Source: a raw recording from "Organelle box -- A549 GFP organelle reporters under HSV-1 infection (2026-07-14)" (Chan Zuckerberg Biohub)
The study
Live A549 human lung adenocarcinoma cells, each well carrying one GFP-tagged organelle marker, are left uninfected or given mCherry-tagged herpes simplex virus 1 (HSV-1) at MOI 3 and imaged on a spinning-disk confocal.

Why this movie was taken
It is one of 32 infected fields with this marker (wells C5, D5), alongside 18 uninfected fields (A5, B5), collected as a survey; nobody chose it for its content. Four panels show one field. Top left: GFP-PNPLA2, a marker for lipid droplets, as a maximum projection that may not span the cells' whole depth. Top right: label-free phase, one plane. Bottom left: the virus's mCherry, which fills infected cells, one plane. Bottom right: Hoechst (DNA), one plane. Six frames, at 0, 3, 6, 9, 12 and 15 h after virus was added; 0.351 µm per pixel. No clock is printed. Cells can move, divide or detach unseen between frames. Fluorescence is reduced in size and shown at fixed contrast with gamma 0.7; the brightest parts can saturate. Bleaching, drift and focus are not corrected. Fields of one well may overlap.

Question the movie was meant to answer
Do the PNPLA2 reporter, cell shape, viral mCherry and nuclear DNA stain change over 15 h after virus is added, and if so, when and in which cells?

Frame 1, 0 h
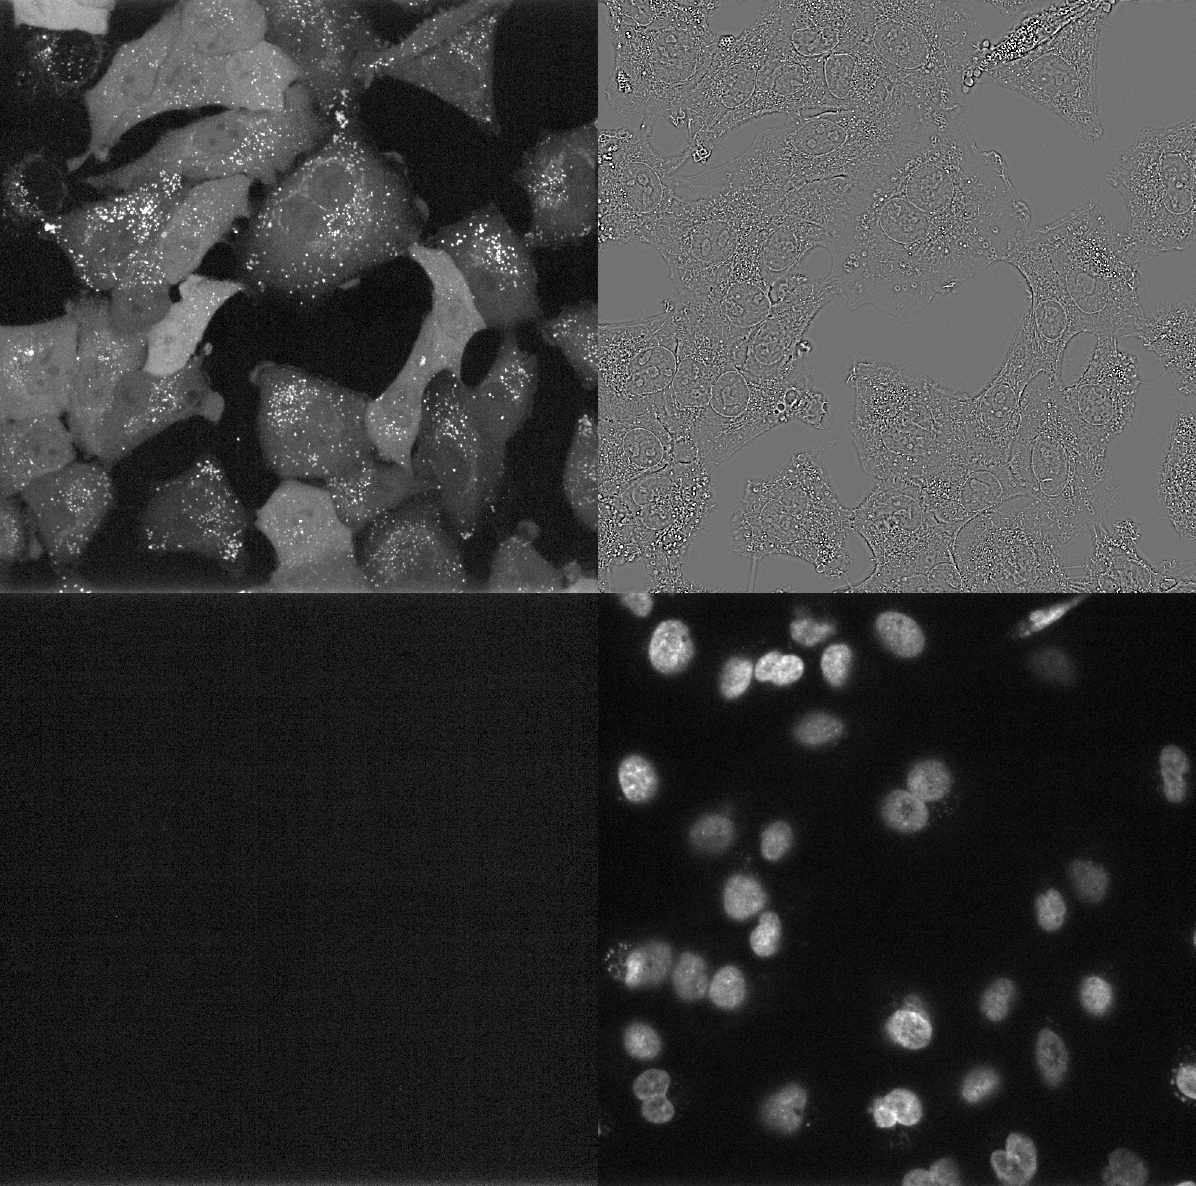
These A549 lung adenocarcinoma cells carry GFP-PNPLA2 (ATGL), the lipase that begins triglyceride breakdown at the lipid-droplet surface. In other work, the enzyme exchanges between droplets and other pools and releases fatty acids for oxidation, signalling and membrane synthesis. HSV-1 typically delivers its genome to the nucleus, expresses genes in a timed cascade, and builds replication compartments that push host chromatin aside. The experiment asks whether and when lipid droplets, cell shape and nuclei change as mCherry reports viral gene expression. At MOI 3, about 95% of cells would nominally receive an infectious dose, though not all need express it together.

At 0 h the cells are in their baseline state, with no mCherry above background, so any virus present has not yet produced detectable reporter. Most are flat, spread and touching neighbours. PNPLA2 marks many droplet-like puncta over a diffuse pool, but cells differ: some have crowded puncta, while several with strong diffuse signal show few, perhaps because they hold less fat or express excess reporter. Most nuclei are oval with textured chromatin, and some are paired or lobed. One narrow, refractile cell with a bright, elongated nucleus already looks stressed or dying, too early to blame on viral replication.

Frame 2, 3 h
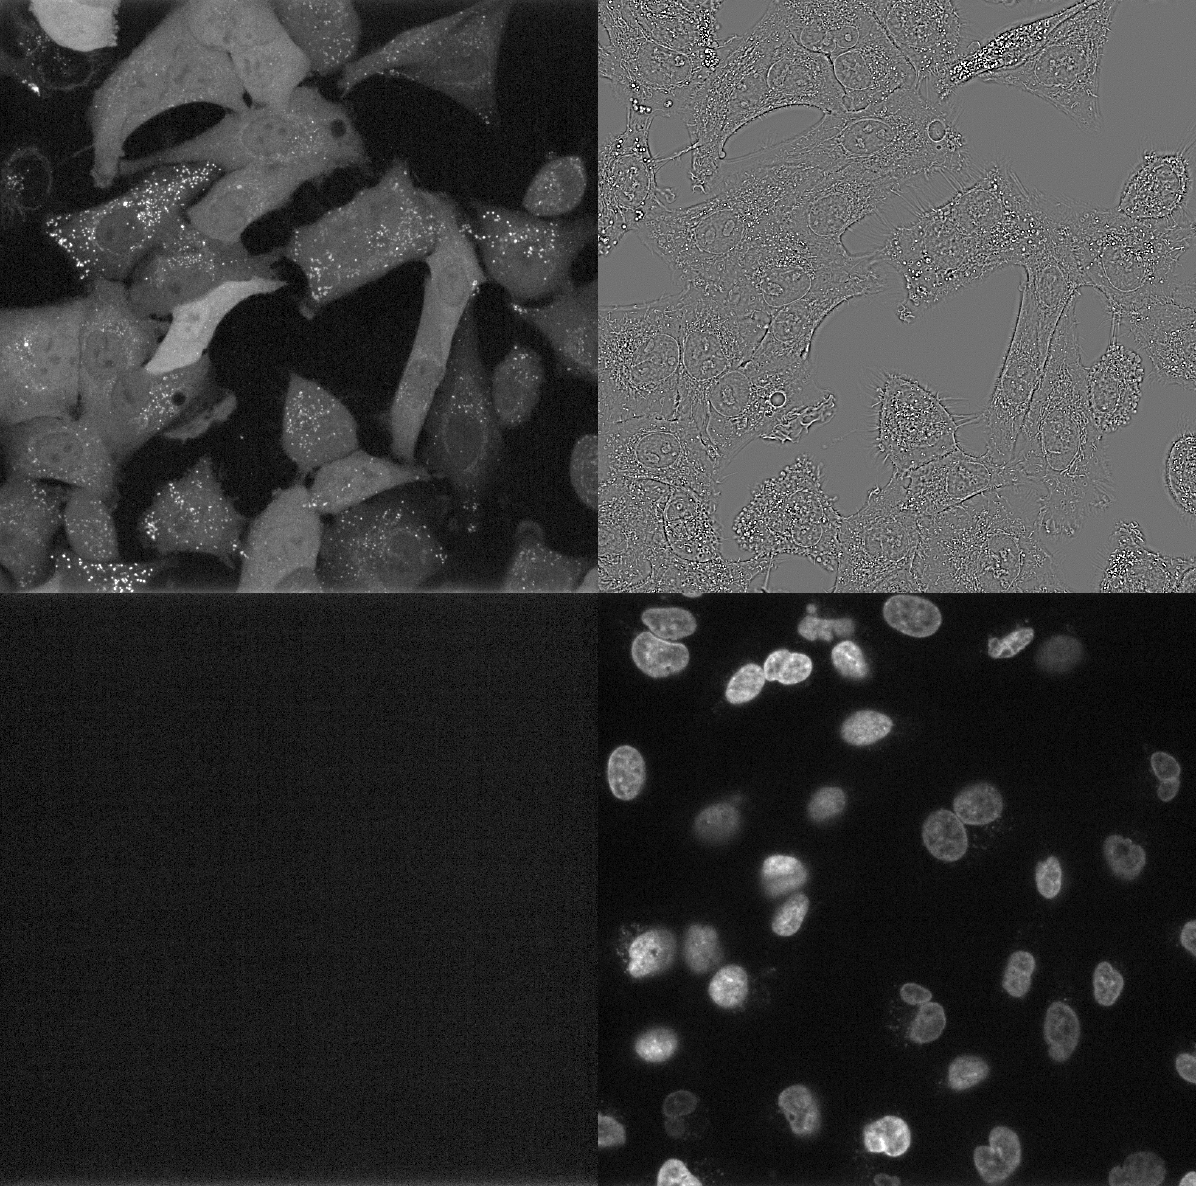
Several cells have pulled in their edges before any infection is reported: mCherry remains at background. The large central binucleate cell and another cell below it now cover less area, with thin retraction fibres marking where their margins had been, and cells on the right have become more compact. This needs actomyosin contraction and loss of peripheral adhesions. Cell cover in the field slips from about 66% to 62% over these 3 h, and two other infected fields also lose a little, whereas of three uninfected fields two gain cover and one barely changes. Early infection is therefore plausible, although ordinary A549 movement still cannot be excluded for any one cell.

Bright PNPLA2 puncta are sparser in some cells, notably one in the upper middle and an elongated one at lower right, but stay crowded in others. Uninfected fields lose punctate signal over the same interval too, so this thinning does not point to the virus. Droplets may have been consumed, or the lipase may have shifted to its diffuse pool. Two cells contain round spaces that exclude PNPLA2, probably vacuoles.

Nuclear rims look crisper, but focus could explain this, so it is not evidence of viral chromatin margination. The narrow refractile cell persists with a shorter nucleus, leaving its death unproven.

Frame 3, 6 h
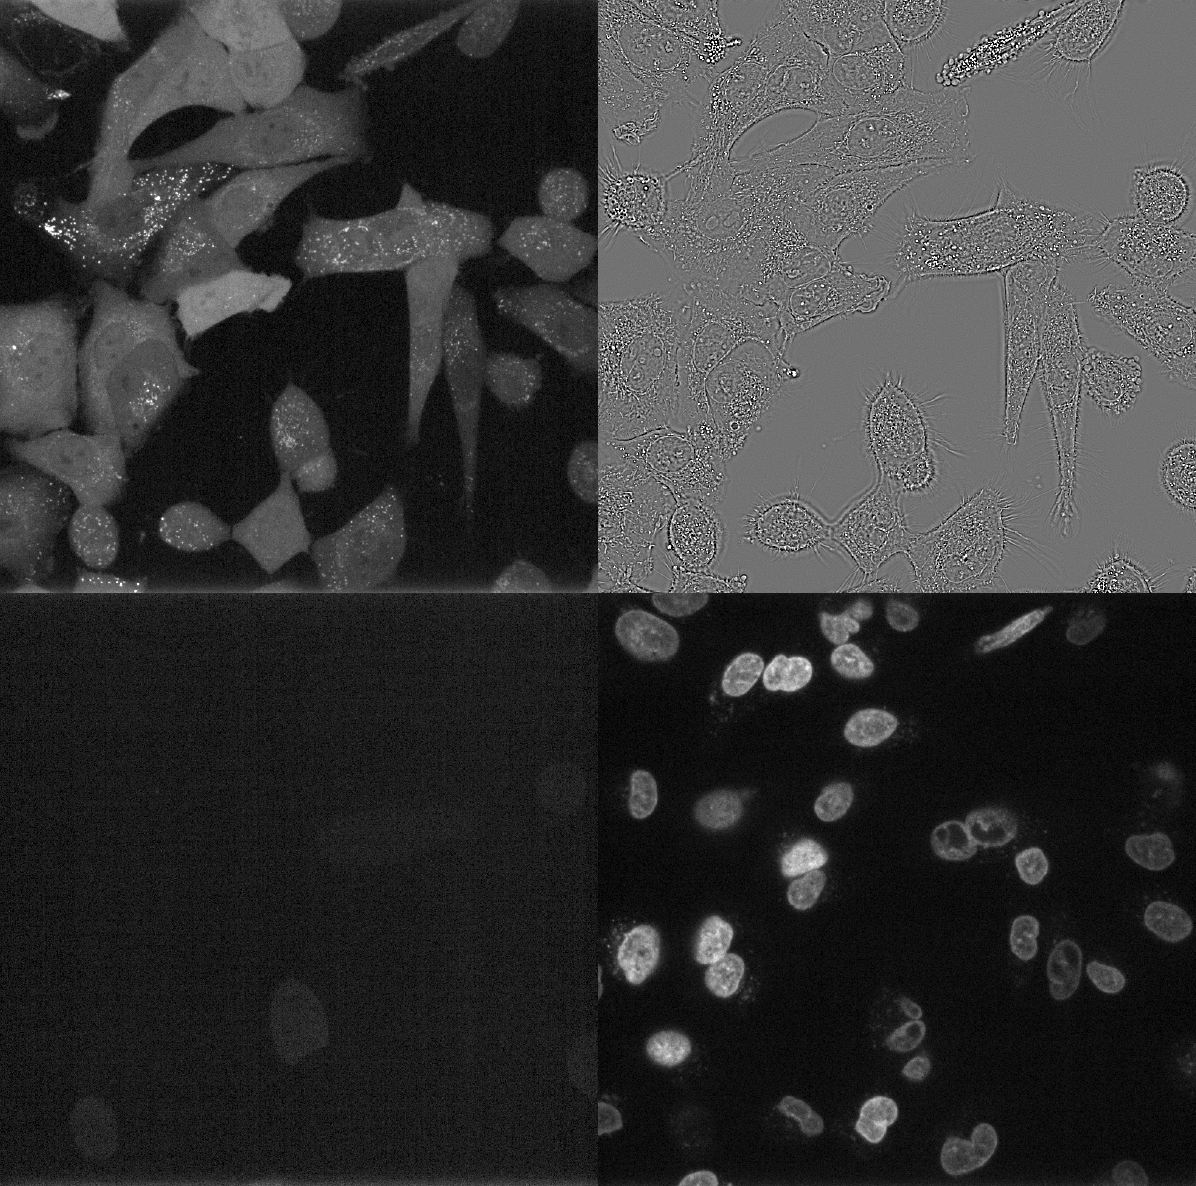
Viral gene expression has now become detectable in a few cells. Faint mCherry fills the ovoid cell in the lower middle, the rounded cell at lower left and rounded cells near the right edge, and is weakest but above background in the central binucleate cell. Both nuclei of the binucleate cell, and one in the lower-middle cell, now contain large Hoechst-poor areas inside a brighter rim. The right-hand cell of an elongated pair has two smaller Hoechst-poor patches in its nucleus although its mCherry is still at background. Growing replication compartments probably displace chromatin in all three cells, in the last before the reporter can be seen, although one plane cannot prove it.

The binucleate cell had contracted by 3 h, strengthening early infection as an explanation for its shape change. Several neighbours have also narrowed or rounded on retraction fibres without clear mCherry, and cell cover falls sharply, from about 62% to 48%. Uninfected fields gain cover over this interval, so the retraction probably belongs to the infected culture; in the negative cells the reporter may lag, or they may respond to signals or stress. The left-hand group stays largely spread, and the cell with strongest diffuse PNPLA2 has broadened.

PNPLA2 puncta are smaller or dimmer in several compact cells, including the binucleate one, but remain bright in a spread upper-left cell. Uninfected cells lose punctate signal too, so droplet consumption or lipase release need not be viral; rounding and incomplete depth coverage could also contribute.

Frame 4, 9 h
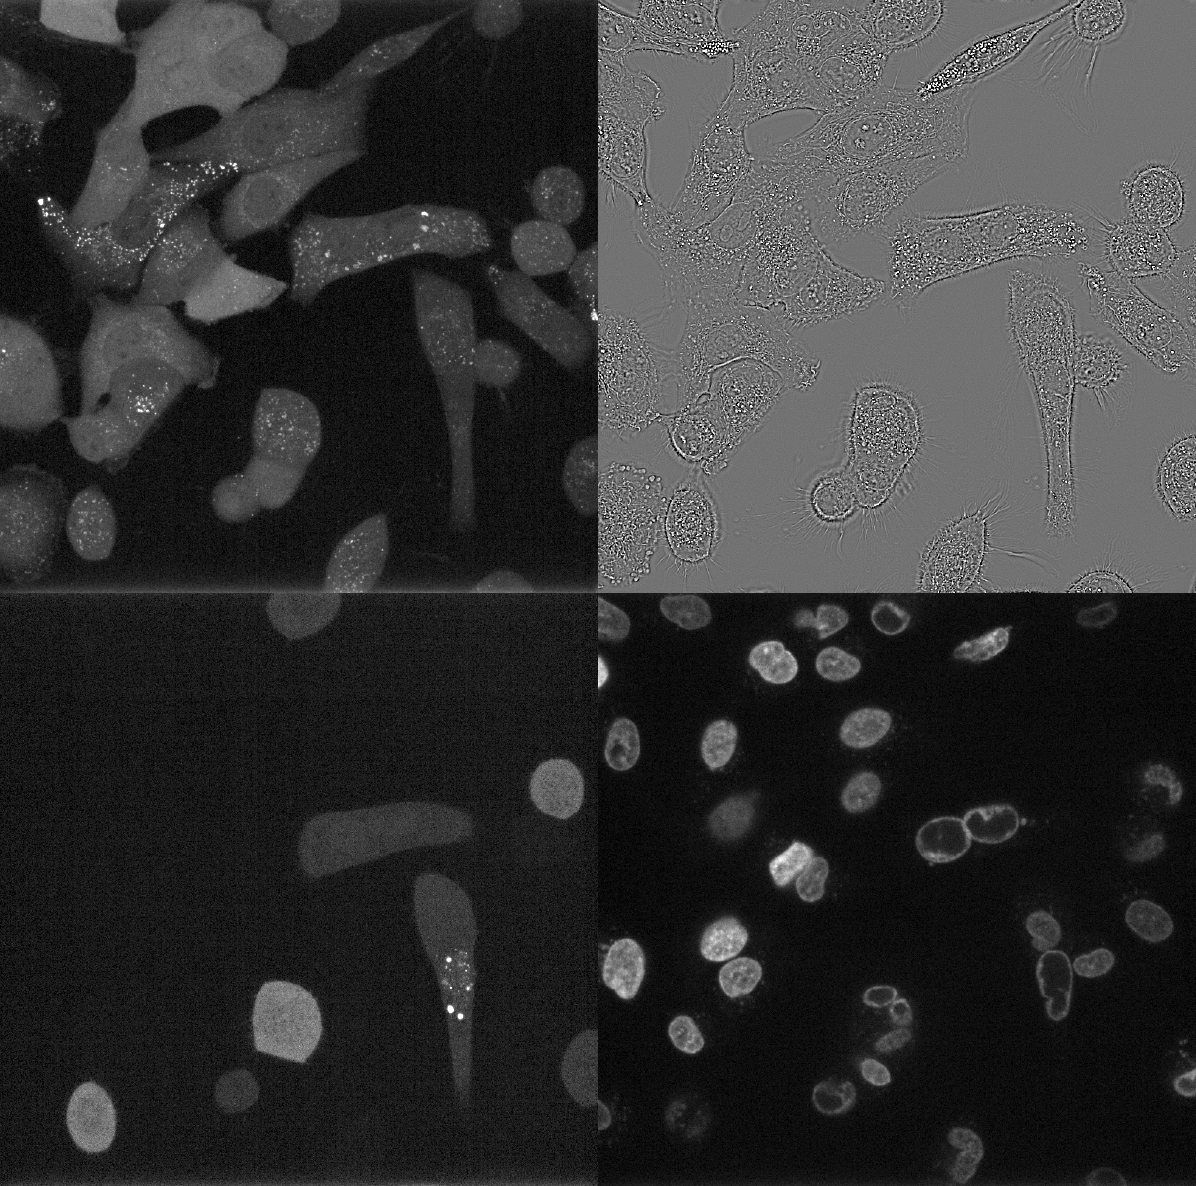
Infection is now well advanced but staggered: mCherry has risen about tenfold in the lower-middle, lower-left and upper right-hand rounded cells, and more modestly in the central binucleate cell. It newly fills an elongated lower-right cell, a top cell and a small rounded cell, and is just detectable in a rounded neighbour of the right-hand cell, while most of the spread left-hand group remains negative. Cells probably differ in incoming genome number, timing of entry or permissiveness; in other HSV-1 infections, reporter onset differs by more than 3 h between cells given the same dose [PMC5671993].

Both binucleate-cell nuclei have swollen since 6 h, leaving Hoechst mainly in a thin rim. The elongated cell's nucleus, only patchy at 6 h, now shows the same pattern as its reporter appears. This strengthens the case for expanding replication compartments displacing chromatin. A left-edge nucleus has dark patches and a rounded top-right cell has a rimmed nucleus, both still without clear mCherry, so chromatin displacement again seems to come first. A compact cell beside the elongated pair remains negative, so rounding still does not identify infection alone.

In the binucleate cell, PNPLA2 now marks fewer small puncta and several larger ones, suggesting droplet clustering or coalescence rather than simple loss. Bright perinuclear mCherry spots in the elongated cell could be aggregates or lysosomal reporter. Two elongated cells now share one outline; overlap or fusion could explain this, though only two of the pair's three nuclei remain in view, so one cell or nucleus may have been lost.

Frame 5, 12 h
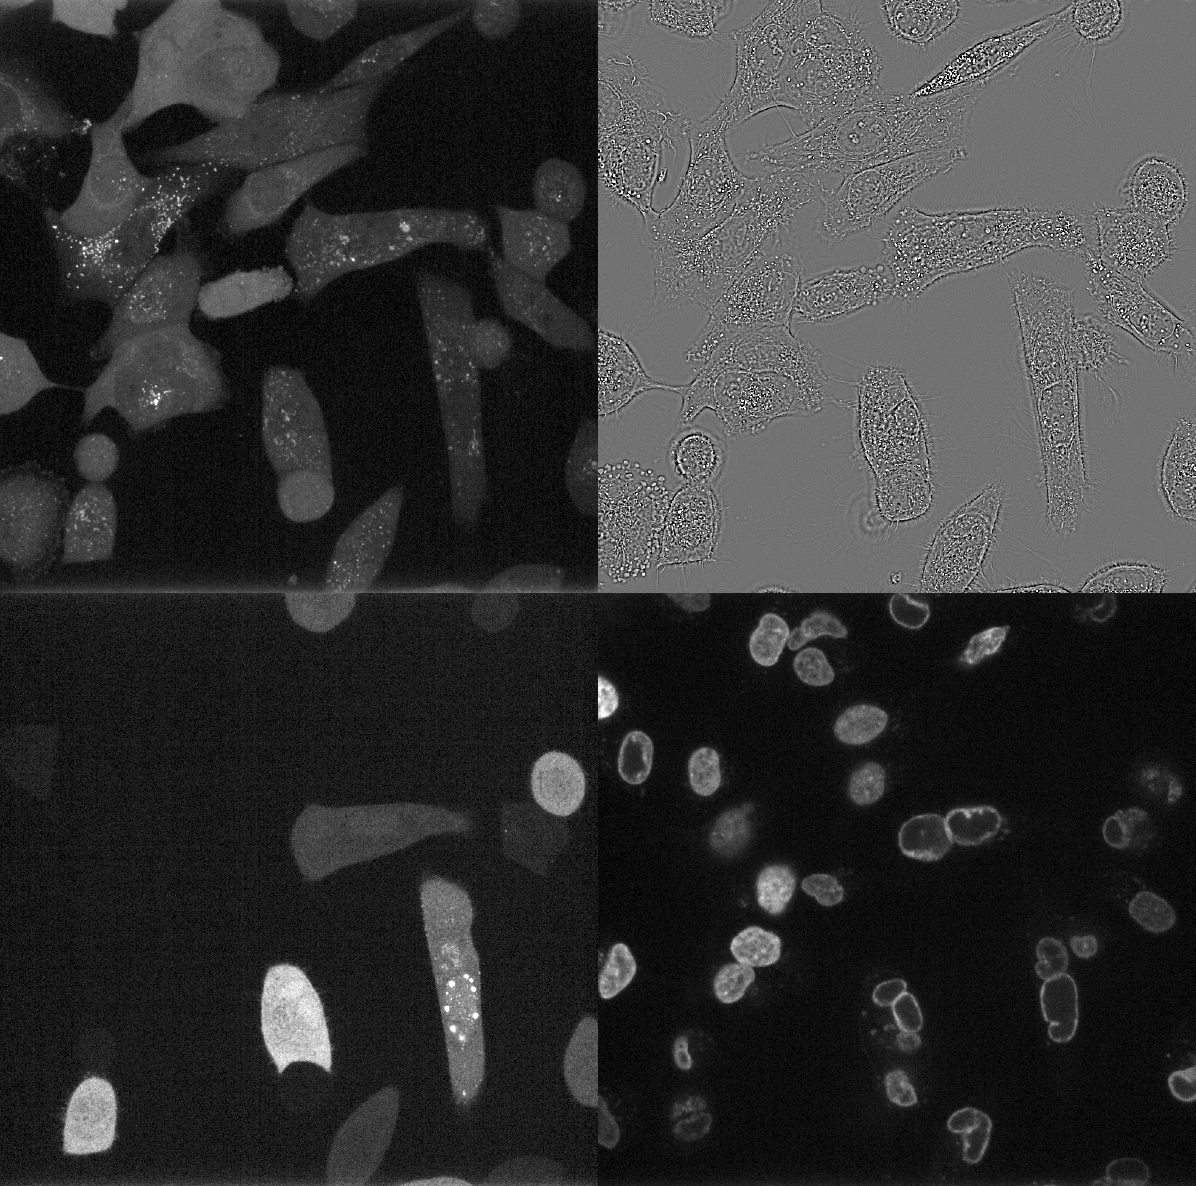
Infection is both intensifying and spreading. mCherry has more than doubled in the lower-middle cell and more than tripled in the elongated outline. It is now clear in a lower spindle-shaped cell and appears faintly in cells at the left edge, top right and lower right edge, while two rounded cells touching strongly positive ones are barely above background. The spindle-shaped, left-edge and top-right cells all have Hoechst-poor nuclear interiors. The left-edge and top-right nuclei were already partly cleared at 9 h, before clear reporter, so replication compartments probably precede visible mCherry there. The binucleate cell shows the same mismatch: its nuclei emptied early, yet its mCherry has risen only slightly, perhaps because viral expression is weak or its flat shape gives less signal.

One infected cell has been lost. The small rounded cell that was mCherry-positive at 9 h has lost its mCherry, PNPLA2 and Hoechst signals, with only a blurred ring left in phase beside the lower-middle cell, so it probably lifted off or ruptured.

The elongated pair shares mCherry throughout one outline, which supports fusion without excluding overlap, and its smaller nucleus is beginning to clear. More and larger mCherry spots encircle its swollen nucleus, suggesting growing aggregates or lysosomal accumulation, and its PNPLA2 puncta are more prominent. PNPLA2 stays clustered in the binucleate cell and is gathering into clusters in the lower-middle cell, while an mCherry-negative left-hand cell keeps crowded puncta. Droplets therefore show no uniform loss. The cell with strong diffuse PNPLA2 has contracted without mCherry.

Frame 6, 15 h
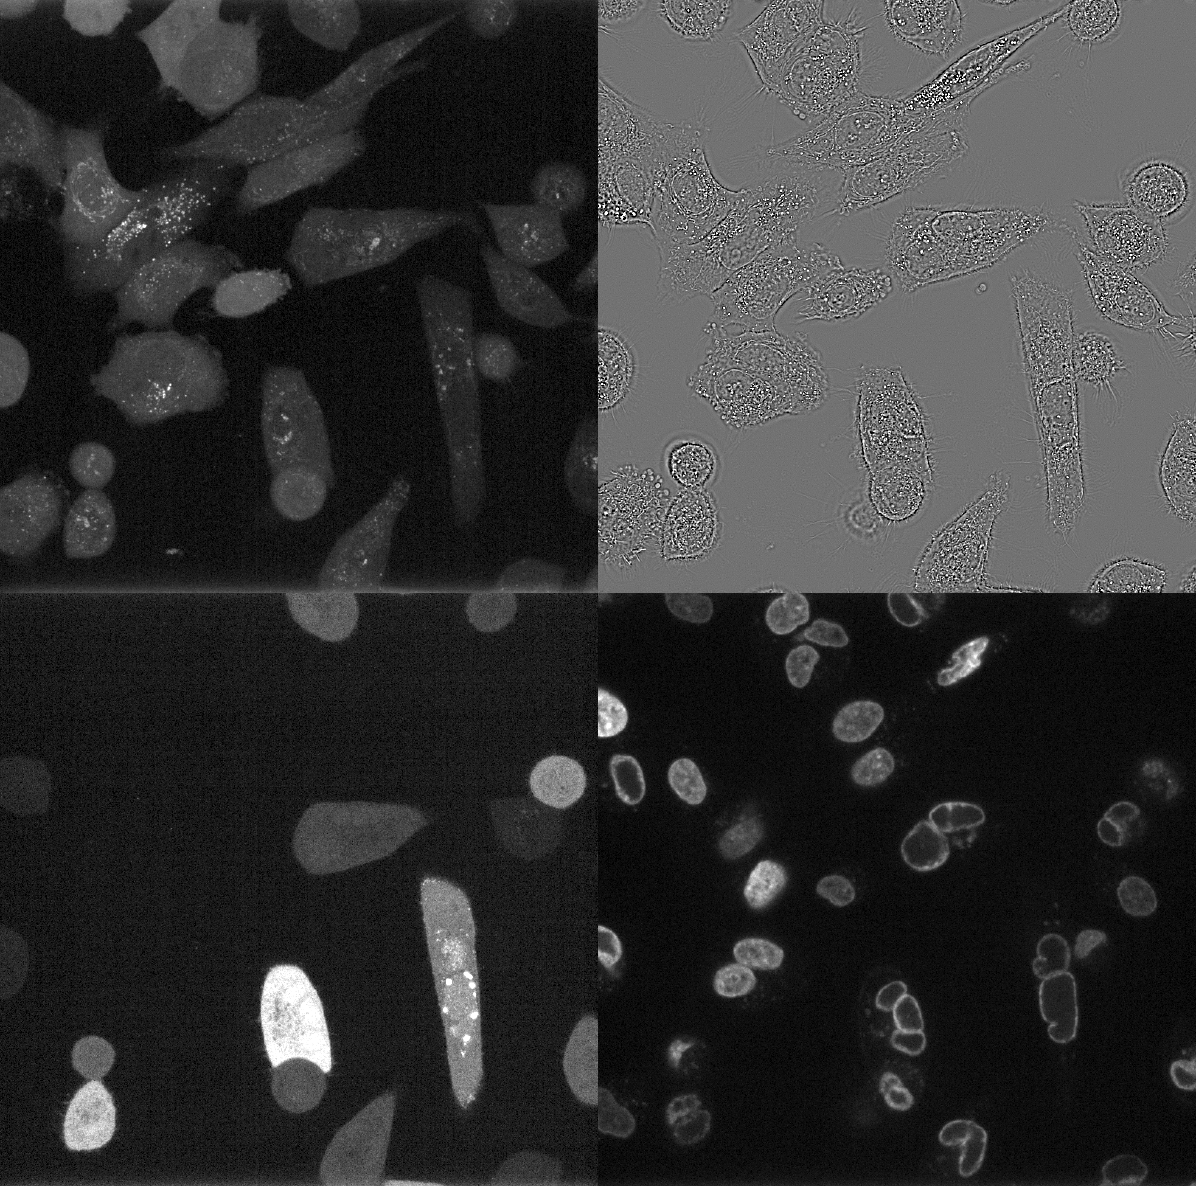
Infection keeps advancing into more cells at 15 h. Two rounded cells, each touching a strongly mCherry-positive cell, have brightened roughly tenfold from a barely detectable signal at 12 h, and the nucleus of the one below the lower-middle cell, partly cleared at 12 h, now has Hoechst-poor areas inside a rim. Spread between touching cells could explain this, but so could slow primary infection. The sharp mCherry step at that boundary argues against fusion there.

A left-edge cell has lost its long process, rounded up, cleared its nuclear interior and turned faintly mCherry-positive. In this cell, rounding and probable replication compartments accompany reporter onset. The binucleate cell has withdrawn its long end, yet its mCherry has not risen since 12 h and is now about an eighth of the lower-middle cell's.

PNPLA2 puncta have gathered into larger clumps in the lower-middle cell, consistent with droplet clustering or fusion. An mCherry-negative left-hand cell also clumps them, so this is not specific to reporter-positive cells. Cell cover has fallen to about half its starting value, whereas uninfected fields grow more crowded over the same 15 h. Much of the left-hand group still lacks mCherry and retains textured chromatin, leaving infection incomplete.

